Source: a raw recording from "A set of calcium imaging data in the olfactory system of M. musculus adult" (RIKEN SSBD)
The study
The authors use in vivo two-photon GCaMP imaging of sensory neuron cell bodies, their axon terminals in glomeruli, and mitral/tufted cells, to compare activity during nasal airflow (natural breathing, artificial sniffing or continuous flow) and during odors at several dilutions.

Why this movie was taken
It is one of many recordings, here butyric acid 1:100 (dilution inferred from the file name) in a living, tracheotomized mouse with artificial sniffing, one cycle per 0.6 s (inferred). GCaMP3 reports calcium in mitral/tufted cells, inferred to be dendrites in glomeruli. Both panels show the same 509 x 509 µm field. Left: gray fluorescence, fixed contrast. Right: dF/F against the 48-53 s mean; black no change, red +30%, yellow +80%, white +150% or more, blue -25%, cyan -50%. 88 frames, 0.429 s apart, cover 39.9-77.3 s of an 81 s recording. Stimulus times are not recorded; odor onset at about 55 s is inferred from sampled trials of the series, offset unknown. A 3-frame running mean and blur are applied, with no motion, bleaching or detector-offset correction. Single sniffs are not resolved; fast flicker or banding may be aliasing.

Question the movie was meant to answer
Does mitral/tufted cell fluorescence change around odor delivery and, if so, where, when and in which direction?

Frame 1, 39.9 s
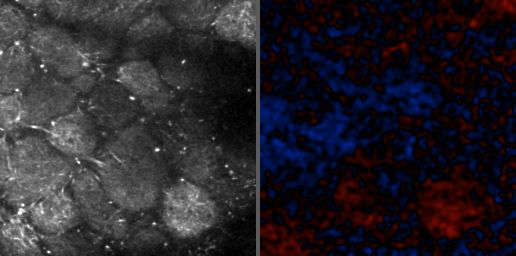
This is the glomerular layer of a living mouse olfactory bulb, where sensory axons carrying the same odorant receptor normally converge on one glomerulus and release glutamate onto the apical dendritic tufts of mitral and tufted cells. Periglomerular and short-axon cells adjust that input, mostly by inhibition, so an odor can either raise or lower a glomerulus's output. GCaMP3 fills the mitral/tufted dendrites: their tufts probably form the rounded territories, roughly 30-150 µm across, while the bright strands running between them are probably dendritic shafts. Brightness here mixes indicator level, tissue depth and resting calcium, so a bright glomerulus is not necessarily an active one.

The experiment asks which glomeruli butyric acid recruits or suppresses, on top of any activity driven by the artificial sniffs, since many sensory neurons are also known to respond to airflow itself.

The network is now in its pre-odor state, about 15 s before the inferred onset. The bright, round glomerulus beside the sparsely labelled region sits modestly above its later reference level, and a group of glomeruli across the field sits slightly below. These shifts are weak and extend over whole neighbourhoods, so they probably reflect slow or sniff-related baseline fluctuation, though small tissue movement could contribute.

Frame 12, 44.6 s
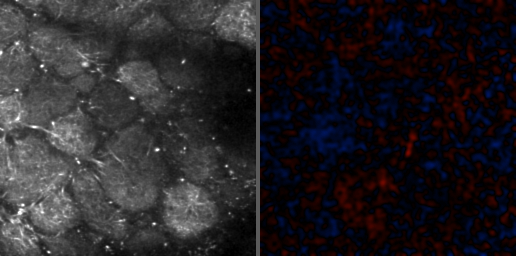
Mitral/tufted dendrites remain in their pre-odor state, with weak calcium fluctuations that differ between glomeruli. The bright round glomerulus loses its early elevation within about a second and then sits at or slightly below reference. The narrow glomerulus between its two larger neighbours stays slightly raised in most frames, while the group that began low recovers, then partly dips again. Some shifts follow single glomerular outlines, which modifies my earlier emphasis on whole neighbourhoods. That fits each glomerulus having its own receptor input and local inhibition, so spontaneous or airflow-driven activity probably contributes, although aliased sniff cycles could produce similar waxing and waning.

One thin process at the edge of the large oval glomerulus goes from slightly below reference to above it by about 42.9 s and stays there. It could be a dendrite with raised calcium, but as it also becomes more visible in the raw fluorescence, a slight focus shift is equally plausible.

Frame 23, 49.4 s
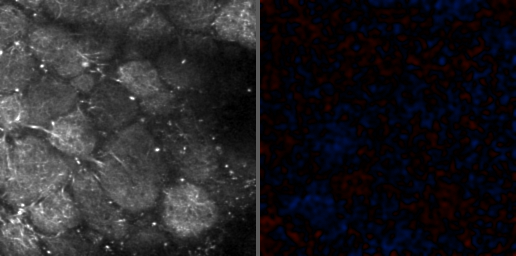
Mitral/tufted dendrites are still in their pre-odor state, and no glomerulus develops a sustained rise or fall. Their weak fluctuations are partly independent: around 46.8 s the bright glomerulus bordering the dim upper region sits slightly above reference while the bright round one dips across its whole outline, and both are back near reference by 47.6 s. Opposite shifts at the same moment argue against a uniform brightness change, and fit separate receptor input and local inhibition for each glomerulus. By contrast, several large glomeruli on the densely labelled side dip together at 47.6 s and are slightly raised by 48.5 s, which could be shared airflow drive, aliased sniffs or slight movement.

The thin process stays raised until about 46.8 s, then fades, so its elevation was temporary; calcium and focus remain indistinguishable. The calmer map from 48 s is partly built in, because these frames belong to the reference period, so it does not show that the network has quietened.

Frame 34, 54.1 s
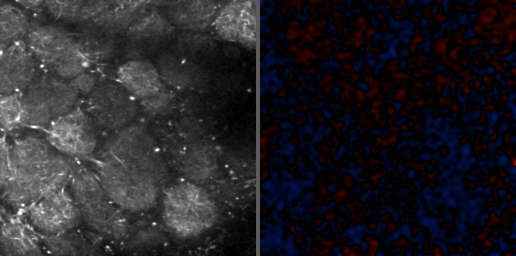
Mitral/tufted dendrites still show only baseline calcium fluctuation, with no sustained odor-like rise or suppression by 54.1 s. The clearest activity-like change is in the small bright glomerulus bordering the largest densely labelled one: its whole tuft territory sits slightly below reference at 49.4 s, slightly above at 50.2 s, and is mostly back by 51.1 s. The bright round glomerulus rises briefly on its own at 51.9 s. Such brief shifts confined to one outline again suggest separate drive to each glomerulus. Sniffs sampled at this frame rate would appear as a false rhythm of about 1.5 s, so a reversal within 0.8 s could be airflow-driven input seen at different sniff phases, though this is not shown.

At 54.1 s, just outside the reference period, the bright round and largest glomeruli dip weakly while parts of the upper field rise. These changes are no larger than earlier fluctuations, so I would not call them odor inhibition or excitation.

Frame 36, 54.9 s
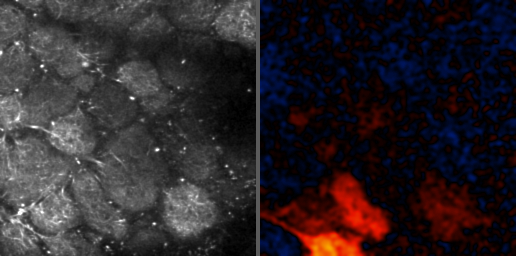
Mitral/tufted cells now show the first clear odor-like excitation, abrupt and selective, close to the inferred onset of butyric acid. Absent at 54.5 s, it appears by 54.9 s. The strongest rise, about +45% on average and up to +65%, fills a glomerulus cut by the field edge; the narrow glomerulus between two larger neighbours rises about 25-30%, and the small bright one beside it less. The bright round glomerulus rises by about 10%, and the largest glomeruli stay near reference.

Sharp boundaries and size set this apart from earlier fluctuations. Receptors sensitive to butyric acid probably drive these glomeruli, with sensory axons releasing glutamate that depolarizes the tufts and admits calcium. A thin strand leading toward the strongest glomerulus also rises, probably a dendritic shaft carrying the activity beyond its tuft.

All the risers lie along one side of the field. The laser reads the field line by line over about 0.4 s, so these glomeruli may simply have been read last, after the odor took effect, and being first here does not show that they respond first. The running mean also blurs onset by about a frame and probably understates the first rise. Weak decreases elsewhere remain within baseline range, so inhibition is not established.

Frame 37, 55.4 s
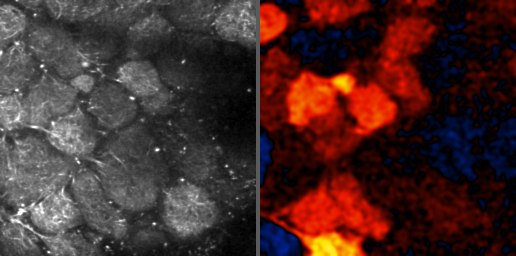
Butyric acid excitation now appears across the field, in a second set of glomeruli that were at reference one frame earlier. A small glomerulus rises to about +65% and the two larger ones flanking it to about +35-40%, and the small one also stands out in raw fluorescence. Others along the upper edges rise by about 20-30%. The first group persists: its strongest member brightens further, the small bright glomerulus catches up with its narrow neighbour, and the bright round one keeps its weak rise near +10%.

The largest glomeruli between the two groups stay near reference, so this is probably not activity spreading from neighbour to neighbour. The 0.4 s step is probably not a true recruitment order either. It matches the line-by-line scan, and in a repeat trial of the same field the two groups appear in the same frame. Odor input probably reaches both within one sniff.

The glomerulus in the corner beside the strongest responder falls about 10% below reference with a sharp outline, and one at the field edge beside the largest glomerulus falls similarly. Both are candidates for lost sensory or airflow drive, or for lateral inhibition, if they last.

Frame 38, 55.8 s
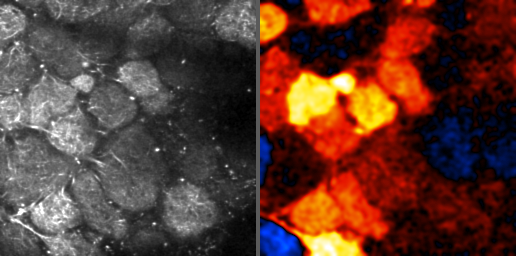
Butyric acid excitation is still climbing steeply, and the later group of glomeruli now rivals the first. The small glomerulus of the trio averages about +135%, its flanking partners roughly +70-100%, and both the small one and one partner brighten plainly in raw fluorescence. The strongest early responder reaches about +115%, while its neighbours rise less, to about +40-55%. Continued sensory glutamate release probably adds calcium faster than the dendrites clear it, and GCaMP3's slow kinetics and the running mean smooth the climb.

Weaker recruitment widens: the bright glomerulus below the trio and the one bordering the dim upper region reach about +35-45%, and the large oval one about +15%. The largest densely labelled glomerulus stays near reference, so input remains selective.

The corner glomerulus falls further, to about -20% across its outline, and the one at the field edge beside the largest glomerulus to about -13%, which strengthens the case for real suppression. Lateral inhibition could do this, but earlier glutamate imaging found that suppressed mitral/tufted calcium was nearly always matched by reduced glutamate input [PMC8059884], so lost sensory drive is at least as likely. A rounded patch in the sparsely labelled region also dips, less certainly given its dim baseline.

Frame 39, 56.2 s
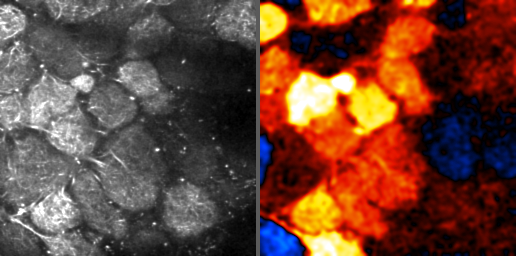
Butyric acid excitation keeps building, and the large oval glomerulus now joins in: it goes from about +15% to +30-35% across its whole outline within one frame. A strand along it rises a little more than its surroundings, probably a dendritic shaft sharing the calcium load. It lags the narrow glomerulus pressed against it, which lies partly in the same scan lines, so this late start is probably physiological. It may reflect a less sensitive receptor needing more odor or another sniff, or slower recruitment through the local circuit.

The responders also diverge. One large partner of the trio climbs to about +135%, while the other gains less, to about +90%, so its calcium influx is probably nearing balance with clearance; the small member is beyond the display scale and cannot be judged. The small bright early glomerulus strengthens to about +70%.

The largest densely labelled glomerulus and the bright round one rise by only about 10%, which could be weak input or light from active tissue out of focus. Suppression reaches about -25% in the corner glomerulus and persists in the one at the field edge beside the largest, and the dips in the sparsely labelled region form rounder outlines, making glomerular suppression there more plausible.

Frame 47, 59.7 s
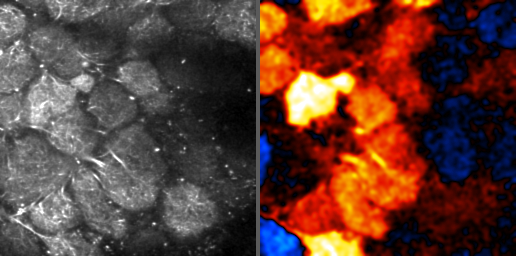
The butyric acid response has moved from a shared climb to glomerulus-specific time courses, some adapting while others sustain. The large trio partner stays near +150%, easing only slightly at the end, while the other partner falls steadily from about +90% to +50%. The bright glomerulus below them is transient, down from about +40% to +10%, and the small bright early responder drops by more than half. Meanwhile the narrow glomerulus beside it and the large oval one reach a plateau by about 57 s and hold there, near +50-55% and +45%.

Because decline and steady plateaus coincide, odor loss or bleaching alone cannot explain them. Receptor adaptation, reduced axonal release and growing local inhibition probably combine differently in each glomerulus; glutamate signals onto mitral/tufted cells are themselves known to adapt, sustain or build differently from glomerulus to glomerulus [PMC8059884].

Strands along the oval glomerulus climb to about +70%, fitting calcium in dendritic shafts, though refocusing may contribute. Suppression persists in the corner and field-edge glomeruli and the sparsely labelled region. The well-labelled glomerulus at that region's far upper edge is first weakly raised, to about +15%, then slips just below reference by 59.2 s, perhaps through adapting input or delayed inhibition.

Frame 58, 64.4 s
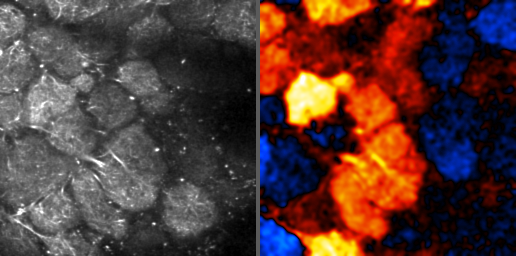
The network settles into a longer-lasting pattern of excited and suppressed glomeruli, with suppression now reaching the largest densely labelled one. Near reference at 59.7-60.5 s, its territory dips in patches from 61.4 s and is weakly below reference, about 5%, across most of its outline by 64.4 s. The bright glomerulus below the trio dips partly too, and the far upper-edge glomerulus deepens to about -15%. Calcium can fall this way only if the tufts had baseline activity to lose, probably spontaneous or airflow-driven. Adapting sensory input or slow lateral inhibition could remove it; slow drift or bleaching may add to the weakest dips.

The small bright early responder keeps fading, to about +10%, the small trio member falls to about +75%, and the large one eases to about +115%, while the narrow and oval glomeruli hold near +45-50%. GCaMP3 generally decays within about a second, so these plateaus imply continuing calcium entry, probably because odor input persists.

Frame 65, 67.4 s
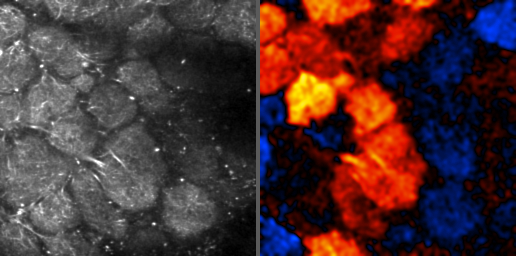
The network leaves its plateau abruptly, and the simplest explanation is butyric acid switching off at about 67 s. No stimulus record confirms this, but two repeat trials of the same field show the same step at the same time, as a timed stimulus would. Most excited glomeruli hold nearly steady to 66.6 s, then fall by 67.4 s: the narrow one from about +45% to +15%, the large trio partner from about +110% to +65%, and the strongest early responder from about +85% to +45%. The oval glomerulus drops less, from about +43% to +31%, perhaps because input or calcium clearance outlasts that of its narrow neighbour, and the trio's other partner barely changes. Sensory glutamate release is probably ending, so clearance overtakes calcium entry; the running mean softens this step.

Suppression also loosens: the corner glomerulus recovers from about -25% to -13%, and the largest densely labelled one returns to reference, which makes bleaching a poor explanation for its earlier dip and fits returning input or release from inhibition. But the bright round glomerulus newly dips by just under 10%, while the one above the trio rises to about +20%. These opposite changes suggest local circuits rebalancing, or renewed airflow drive in some glomeruli.

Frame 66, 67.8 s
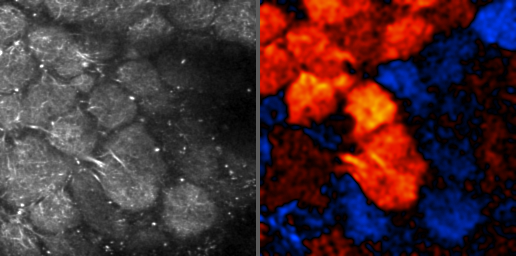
The inferred odor-off transition splits into decay, undershoot and rebound. The large trio partner drops from about +65% to +40% and the strongest early responder nearly reaches reference, as expected when sensory glutamate release stops and the tufts clear calcium. The narrow glomerulus passes reference to about -15% across its outline. Clearance alone would stop at baseline, so its ongoing drive must also have dropped, probably through adapted sensory terminals or lingering inhibition.

The bright glomerulus bordering the dim upper region falls within one frame from near reference to about -15%, now one of the clearest suppressed territories. The trio's other partner instead climbs to about +55%, the glomerulus above the trio rises to about +30%, and the oval one holds near +30%. Rebound from inhibition or renewed airflow drive could explain these rises. The corner glomerulus returns to about reference, so its odor-period suppression has lifted, and the largest densely labelled one edges slightly above it.

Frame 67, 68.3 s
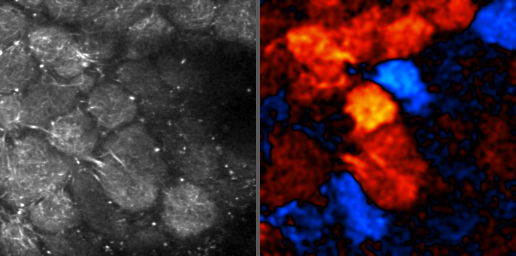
Mitral/tufted cells move further into a post-odor state in which excitation clears from some glomeruli, suppression deepens in others and a third set switches on. The large trio partner drops from about +40% to +10%, lowest in its lower half, and its small neighbour falls with it, as expected if glutamate release has stopped and calcium clearance dominates. The oval glomerulus now follows, to about +20%, with its strands fading more slowly.

A row of glomeruli along the upper edge rises to about +25-40%, including two that had hardly responded to the odor. These look like off-responders: input or local inhibition may be rebounding, and some mitral/tufted cells are known to signal falls in odor concentration [PMC6397952].

The glomerulus bordering the dim upper region sinks from about -15% to -35% and visibly dims in raw fluorescence, while the trio's other partner, directly beside it, holds near +55%. Such a sharp opposition is hard to explain by movement or bleaching. The sunken glomerulus probably had substantial baseline drive, now removed by adapted sensory input or inhibition; lateral inhibition from its active neighbour is possible but unproven.

The narrow glomerulus deepens to about -20%, strengthening its undershoot. The bright round glomerulus and sparsely labelled region recover toward reference, so suppression is not network-wide.

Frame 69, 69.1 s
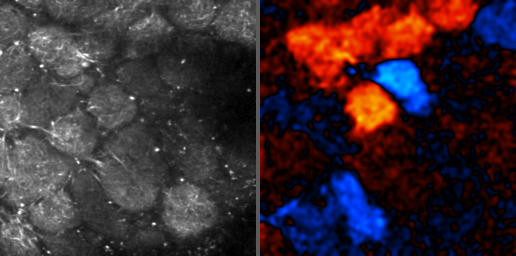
The oval glomerulus now ends its response: its tuft falls from about +20% to +10% by 68.7 s and sits just above reference at 69.1 s. Its strands collapse with it, so most of their earlier rise was probably calcium in dendritic shafts rather than refocusing. Unlike its narrow neighbour, which stays near -20%, the oval tuft has not undershot. Its drive may therefore have returned to roughly the pre-odor level, while the narrow glomerulus remains inhibited or lacks baseline input.

The large trio partner continues down, its lower part slipping weakly below reference. The other partner stays near +55%, and the glomeruli along the upper edge hold at roughly +30-40%. Slow GCaMP3 decay alone cannot explain such persistence; renewed airflow drive, lingering odor or rebound from inhibition remain possible. The suppressed glomerulus beside that partner stays near -40%, whereas the far upper-edge one recovers toward -15%, so suppression also ends on separate schedules.

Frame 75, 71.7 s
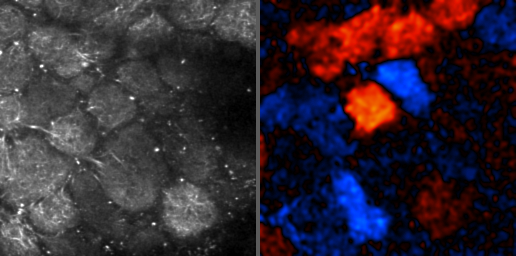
The network is relaxing slowly toward its pre-odor state, while the undershoot spreads to earlier responders. The large trio partner, one of the strongest odor responders, now sits about 7% below reference, mainly in the lower half of its tuft, and the glomerulus below the trio has dipped similarly. Like the narrow glomerulus, still just beyond -20%, both may have lost some spontaneous or airflow-driven input through adapted sensory axons or lingering inhibition. Their decline is gradual, so calcium has not simply decayed to baseline. The oval tuft settles around reference.

The trio's other partner peaks just above +60% at 69.6 s, then eases to about +45%, and the upper-edge group weakens to roughly +15-25%. This fall, over about two seconds, fits waning drive better than GCaMP3 clearance alone. The suppressed glomerulus beside that partner recovers to about -25% and brightens slightly in raw fluorescence. Their parallel relaxation is compatible with lateral inhibition easing, but independent recovery would look the same.

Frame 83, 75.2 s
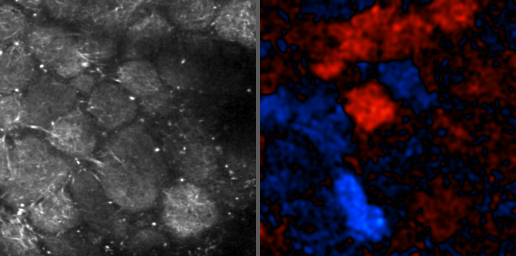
Mitral/tufted cells continue their slow return to baseline, with late excitation and suppression fading together. The trio's other partner declines from about +45% to +25%, and the upper-edge group weakens to roughly +5-15%. Over the same 3.5 s, the suppressed glomerulus beside that partner recovers from about -25% to -10% and brightens in raw fluorescence. This is too slow for GCaMP3 clearance alone, so the underlying drive is probably readjusting as sensory terminals recover or inhibition eases. Their continued parallel course keeps lateral inhibition plausible without establishing it.

The narrow glomerulus stays near -20%, while the large trio partner and the glomerulus below it remain weakly suppressed. Recovery therefore differs between glomeruli, perhaps through lasting sensory adaptation or local inhibition; slow focus drift could contribute to the weaker dips.

The lower part of the glomerulus above the trio fades until about 73 s, then rises again by about 74.7 s, possibly from a local burst of airflow-driven input, though aliased sniffing could look similar.

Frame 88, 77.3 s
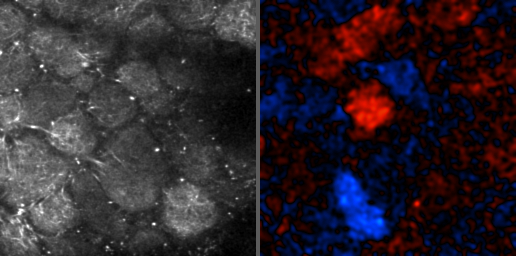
The network is still near, but not fully at, its pre-odor state about 10 s after the inferred odor-off, and recovery has become uneven. The upper-edge group stays weakly raised, at roughly +5-15%, while the trio's other partner stops declining and hovers around +17-25%. The narrow glomerulus remains near -20%, so its loss of baseline drive outlasts the response itself, probably through adapted sensory input or persistent inhibition.

Several neighbours also fluctuate together: the trio's other partner, its suppressed neighbour and the bright glomerulus below the trio are all slightly lower around 76.0-76.4 s and higher by 77.3 s, when the glomerulus below the trio comes close to reference. Shared airflow drive, aliased sniffs or slight movement could cause this. Moving in the same direction gives no support to inhibition of the suppressed glomerulus by that partner, so their earlier parallel relaxation may simply be independent recovery. The final step rests on one noisier frame, so lasting recovery is not established.

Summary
Olfactory sensory axons expressing the same receptor normally converge on one glomerulus and excite mitral/tufted dendrites, while local interneurons shape that input. GCaMP3 reports the resulting dendritic calcium. From 39.9 to 54.5 s, the tufts showed only weak fluctuations, probably spontaneous or sniff-driven. At 54.9-55.4 s many glomeruli rose abruptly, with the large oval one lagging slightly, while the corner glomerulus and one at the field edge beside the largest fell below reference. Responses then diverged by 59.7 s: the large trio partner stayed near +135-150%, others adapted or held a plateau, and suppression later reached more glomeruli. Around 67 s, probably at odor-off, most strong responders decayed as calcium clearance overtook entry. The narrow glomerulus undershot its baseline, the one bordering the dim upper region became suppressed to nearly -40%, the corner one recovered, and a row of upper-edge glomeruli rose. By 77.3 s most territories were near reference, but the narrow glomerulus remained near -20% and the trio's other partner near +25%.

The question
The movie answers this largely. Fluorescence clearly changes in both directions, glomerulus by glomerulus. Excitation begins at 54.9 s, after 15 s without comparable change, and dominates at 59.7 s. Suppression is clearest in the corner glomerulus from 55.8 s until about 67 s and, after the inferred offset, in the narrow glomerulus and the one bordering the dim upper region at 68.3 s. The map reorganizes at 67.4-68.3 s. Two repeat trials of the same field show nearly the same onset, offset and signs in the same glomeruli, so these changes follow a timed stimulus and are not chance fluctuation, movement or bleaching; weak dips remain uncertain. Without stimulus times or a blank trial, the exact onset and offset and the specificity for butyric acid are inferred. Airflow-driven activity cannot be separated out.

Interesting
1. Some upper-edge glomeruli hardly responded during the odor, yet rose to about +30% after it ended, in all three trials. This could be rebound from inhibition, returning airflow drive, or cells that signal falling odor concentration, which are known in the bulb [PMC6397952]. I am sure of the late rise, but not of its cause. Logged odor valves, blank trials and sensory-axon imaging would help separate these.

2. The narrow glomerulus went from about +50% to near -20% and stayed there for 9 s, again in all three trials. Adapted sensory terminals or lasting inhibition could have removed its baseline drive. Earlier work found suppressed mitral/tufted calcium nearly always matched by reduced glutamate input [PMC8059884], which favours the sensory side. The undershoot is clear; the mechanism is a guess. Simultaneous axon and dendrite imaging, a GABA-B blocker and a test without nasal airflow would distinguish them.

3. The apparent steps at 54.9 and 55.4 s are probably not a recruitment order, because the field is scanned line by line over 0.4 s and in one repeat both groups appear together. The large oval glomerulus is different: it lagged its neighbours by roughly 0.3-0.9 s in every trial, perhaps through lower receptor sensitivity or slower local recruitment. Faster imaging locked to sniffs, across dilutions, would test whether it advances at higher concentration.

